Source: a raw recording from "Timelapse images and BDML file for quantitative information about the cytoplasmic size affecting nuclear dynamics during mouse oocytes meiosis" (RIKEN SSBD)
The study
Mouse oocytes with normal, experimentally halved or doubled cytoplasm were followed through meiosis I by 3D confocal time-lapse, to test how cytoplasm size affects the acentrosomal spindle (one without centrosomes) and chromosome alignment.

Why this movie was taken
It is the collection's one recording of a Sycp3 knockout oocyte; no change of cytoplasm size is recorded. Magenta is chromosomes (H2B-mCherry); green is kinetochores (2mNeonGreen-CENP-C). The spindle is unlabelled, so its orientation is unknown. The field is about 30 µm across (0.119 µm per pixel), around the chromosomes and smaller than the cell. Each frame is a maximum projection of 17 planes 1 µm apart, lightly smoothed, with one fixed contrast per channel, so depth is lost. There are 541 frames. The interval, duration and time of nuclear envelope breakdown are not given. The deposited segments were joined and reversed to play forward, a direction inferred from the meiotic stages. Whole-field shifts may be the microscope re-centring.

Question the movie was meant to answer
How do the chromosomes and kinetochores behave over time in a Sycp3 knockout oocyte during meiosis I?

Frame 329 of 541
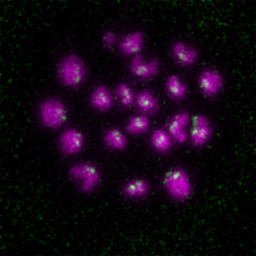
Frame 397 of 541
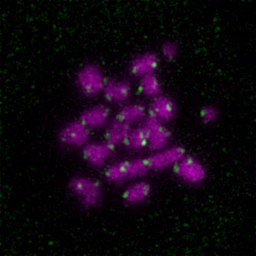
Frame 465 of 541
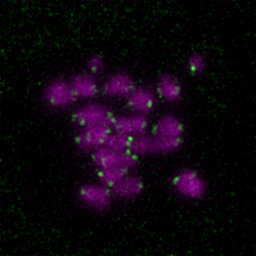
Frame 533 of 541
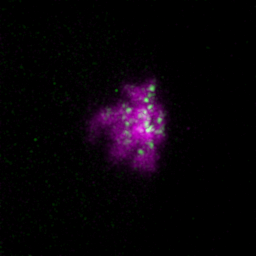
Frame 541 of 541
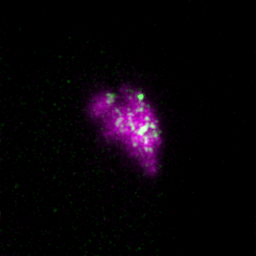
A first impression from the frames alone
Two partners in the same cell take different routes: one probably divides into sisters, the other goes whole. Seen, from the notes: one small body splits into two pieces, each with about half the H2B of the other univalent, and they go to opposite sets. The other stays whole and joins one set. Known: univalents can predivide in meiosis I. Inference: the two univalents, probably of the same chromosome and sharing one cytoplasm and spindle, differed in whether their sister kinetochores attached to opposite poles. The fate is then set locally, by attachment or sister-kinetochore fusion, rather than by chromosome identity or cell state.

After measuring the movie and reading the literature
One unpaired chromosome splits, its partner stays whole
In this one mouse egg cell, one of two small unpaired chromosomes splits into two similar halves pulled to opposite sides while the other goes whole to one side, an error ("unbalanced predivision") already reported in 2015 in an egg with the same mutation.

First, what could not be tested. Only projections of one oocyte are available. There is no spindle label, no chromosome-specific label and no other movie, so the cause, the homology and repetition are untested. A CENP-C balance was tried and failed: each half carries far less than half of the partner's signal.

An oocyte entering meiosis I should carry 20 paired chromosomes. This Sycp3 knockout shows 21 bodies in three clear frames, 147, 151 and 155; other segmented frames gave 18-22 where bodies touch. Two bodies are far smaller than the rest, each about a quarter of the median H2B in those frames. That fits 19 bivalents and the two unpaired copies of chromosome 19, inferred from size.

The two overlap at 496-498 and 503-504, so I name them from 505: A left, B right. At 513 A lengthens along the division axis with CENP-C at both ends. At 514 it is two bodies 2.3 um apart, and by 519 these are 11.4 um apart, one with each set. The halves are about half of B each, summing to 0.92-1.03 of B with a local background or 1.00-1.20 with a global one. Against A itself they sum to 1.10-1.47, so the balance is approximate. Projection hides signal while bodies overlap, and the whole-field total also rises. The brightest CENP-C spot is on the poleward face in 12 of 12 half-frames of this one event, though two are weak. B stays one body and joins the right set. Projection could distort the amounts, but hardly create two bodies followed apart over six frames while A vanishes.

So the observation holds, for one event in one oocyte: sister separation of one univalent and whole segregation of the other. The interpretation is partly supported. Homologues sharing a cell but differing in fate imply a local difference, but attachment was not seen. B also has two CENP-C spots at 513-514, so it may have been partly bi-oriented itself, and A may have had weaker cohesion.

The outcome is published. Sakakibara et al. (PMC4507009, opened) describe, in the legend of Supplementary Movie 5, a young Sycp3 knockout oocyte whose univalents "underwent unbalanced predivision". They found the same outcome in 7 of 20 erring aged BDF1 oocytes and explained predivision by bipolar attachment of sister kinetochores. What is left as new here is a rough H2B comparison of halves with partner. The source paper could not be opened; the file name suggests its Figure 7B shows this cell. A clean example of a known error, of low interest.

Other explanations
1. Projection artefact: part of another chromosome appears beside A. Against: A disappears as the halves part, and the halves are followed over six frames to 11 um. For: depth is lost, and the halves sum to 1.10-1.47 of A itself, though field total rises too. Likelihood 0.04.
2. Acentric fragment. Against: poleward CENP-C in 12 of 12 half-frames of this one event. For: half CENP-C is faint and does not sum. Likelihood 0.02.
3. A was a tiny bivalent and its split is homologue separation. Against: 21 bodies, and A about equal to B. Likelihood 0.03.
4. Movie played in the wrong direction here. Against: ordered stages, from germinal-vesicle chromatin to bivalents to anaphase. Likelihood below 0.01.
5. A's sister cohesion was already weak before anaphase. For: A's CENP-C is fainter than B's from 507. Against: A stays one body to 513. This modifies the cause, not the outcome. Likelihood as a contributor 0.15-0.3.
6. B was merotelic or partly bi-oriented and resolved to one side. For: two CENP-C spots at 513 and 514, both close together by 517. Against: one of the two may belong to a neighbour. Likelihood 0.3.

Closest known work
Nearest, opened: PMC4507009 (Sakakibara et al. 2015). Same: Kitajima laboratory at RIKEN, live Sycp3-/- oocytes with CENP-C and H2B-mCherry, 30.4 um field, 256 x 256 pixels, 17 planes. Supplementary Movie 5 legend, for a young Sycp3-/- oocyte: "The set of univalents underwent unbalanced predivision." It also reports unbalanced predivision in 7 of 20 erring aged BDF1 oocytes, and attributes predivision to bipolar attachment of sister kinetochores. Different: 2mEGFP rather than 2mNeonGreen tag and 1.5 um rather than 1 um planes, so probably another recording; I did not see the movie itself.

Left as new: only the approximate H2B comparison of the halves with the intact partner, and the faint, stretched CENP-C of the body that split. Neither changes the published conclusion.

PMC3898714 (opened in passages): univalents and the checkpoint; different question. It cites Kouznetsova et al. 2007 Nat Genet (not opened), on bi-orientation of achiasmatic chromosomes in mouse meiosis I; that it used Sycp3 nulls is from memory.
PMC4755749 (not opened, abstract opening only): sister kinetochore splitting in human oocytes.
PMC7253481 (opened in passages): same laboratory, different question.

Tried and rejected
H2B balance of A against its own halves: inexact. Sum is 1.10-1.47 of A in fixed discs. Part is disc truncation of the stretched A, part the projection (overlap and thickness hide signal until bodies part) and general brightening. Equality with the parent is therefore only approximate.

CENP-C balance: failed; halves are far below half of B.

Pre-anaphase kinetochore layout: too noisy to show bi-orientation of A against mono-orientation of B. Only 513 is clearly two-ended for A, and B has two spots at 513-514.

Tracing the split body before 505 was not used: A and B overlap at 496-498 and 503-504, so identities may swap. The B seed at 492 in a check missed the body, and 495 is unreliable.

The sign-test p of a check is not used, since the 12 half-frames are repeats of one event.

Splice check: no identical frames. Registration correlation falls to about 0.7 at 512-517 because chromosomes move and part.

